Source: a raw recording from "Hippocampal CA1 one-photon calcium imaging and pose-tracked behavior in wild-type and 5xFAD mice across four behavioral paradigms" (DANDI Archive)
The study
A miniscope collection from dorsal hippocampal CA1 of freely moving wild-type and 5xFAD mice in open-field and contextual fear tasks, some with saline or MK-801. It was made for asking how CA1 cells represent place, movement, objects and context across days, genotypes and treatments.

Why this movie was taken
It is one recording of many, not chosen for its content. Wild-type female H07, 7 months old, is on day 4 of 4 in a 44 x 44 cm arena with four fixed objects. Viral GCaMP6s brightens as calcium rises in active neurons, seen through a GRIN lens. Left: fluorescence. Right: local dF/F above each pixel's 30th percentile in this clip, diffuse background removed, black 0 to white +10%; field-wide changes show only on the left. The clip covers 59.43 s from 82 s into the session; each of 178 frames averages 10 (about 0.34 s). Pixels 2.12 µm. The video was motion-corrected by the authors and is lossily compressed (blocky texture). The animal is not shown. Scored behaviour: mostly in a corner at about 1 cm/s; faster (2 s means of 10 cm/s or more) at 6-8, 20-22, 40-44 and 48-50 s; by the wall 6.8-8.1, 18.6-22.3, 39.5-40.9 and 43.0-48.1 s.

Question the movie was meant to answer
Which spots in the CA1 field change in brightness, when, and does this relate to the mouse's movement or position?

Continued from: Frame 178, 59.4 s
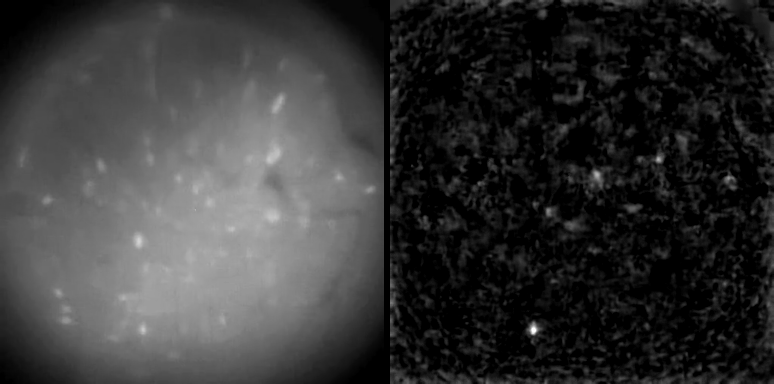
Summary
CA1 cells fire sparsely, and GCaMP6s turns their bursts into calcium signals that outlast the spikes. About ten cells were active at 0 s, and activity then passed between small subsets, whether the mouse was slow or running. Most cells brightened within a second and dimmed over several, fitting bursts followed by calcium clearance; a few stayed on longer, probably by firing repeatedly.

One sequence recurred. Two cells fired together as she reached the wall at 7.1 s, a compact cell followed at 9.1-9.7 s as she left, and another dominated from 10 s. At the third wall visit (38.6-44.7 s) the same cells fired in the same order with a similar delay; at the second (20-22 s) only the first two returned, weakly. Other recruitment came during slow behaviour (8.7-14.8 s, 30.6-36 s). The broadest came along the wall at 43-48 s, at moderate speed, then contracted to a few cells by 59.4 s. Field-wide fluorescence rose 30-50% around the visits, probably largely through neuropil and out-of-focus cells, and peaked within 0.3 s of each of the four wall exits.

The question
Largely, for this clip. Soma-sized spots and their timing are clear: the vessel-side cells at 10.7 s, the pair at 31.6 s, the many sources at 48.0 s and the lens-edge cell at 59.4 s. Field-wide fluorescence follows speed with a lag of up to about 2 s (r about 0.7) and peaks at 8.4, 22.5, 41.0 and 48.4 s, just after wall exits. It also rose by nearly a fifth at 34.6-36.9 s while she was slow, and in another moving mouse it did not follow speed. Several cells relate to the wall trips: their joint pattern at 7-10 s recurs at 39-43 s far above chance (r about 0.5, shuffled 99th percentile about 0.2), which fits place cells on a similar route. The link is not exclusive, since one of them also fired strongly in the corner at 30.6-37 s. With four bouts, few visits and no coordinates or head direction, place, wall and stereotyped movement cannot be separated.

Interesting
1. The same cells fired in the same order on two wall trips 32.6 s apart. A shared route through several place fields is the likeliest cause; repeated behaviour is the main alternative. Confidence is high for the repetition, moderate for place. Aligning the cells with tracked position and heading over the whole session would test it.

2. Recruitment was broadest along the wall at 43-48 s, between fast bouts, and shrank during the next run. This could reflect boundary coding, many fields crossed, or arousal. Confidence is moderate: cells took separate courses and the tissue hardly moved, but steadily bright structures gained some contrast too. Comparing many matched wall and centre passages, with a calcium-independent reference channel, would help.

3. Field-wide fluorescence began rising before or around wall arrival and peaked at each wall exit. Approach, arousal or a lagged sum of firing may drive neuropil more than speed does. The rise is nearly uniform, but bright cells do not scale with it, so a lamp change is unlikely. Confidence is high for the timing, low for the cause. Regressing neuropil on speed, wall distance and pupil size, with a reference channel, would separate these.

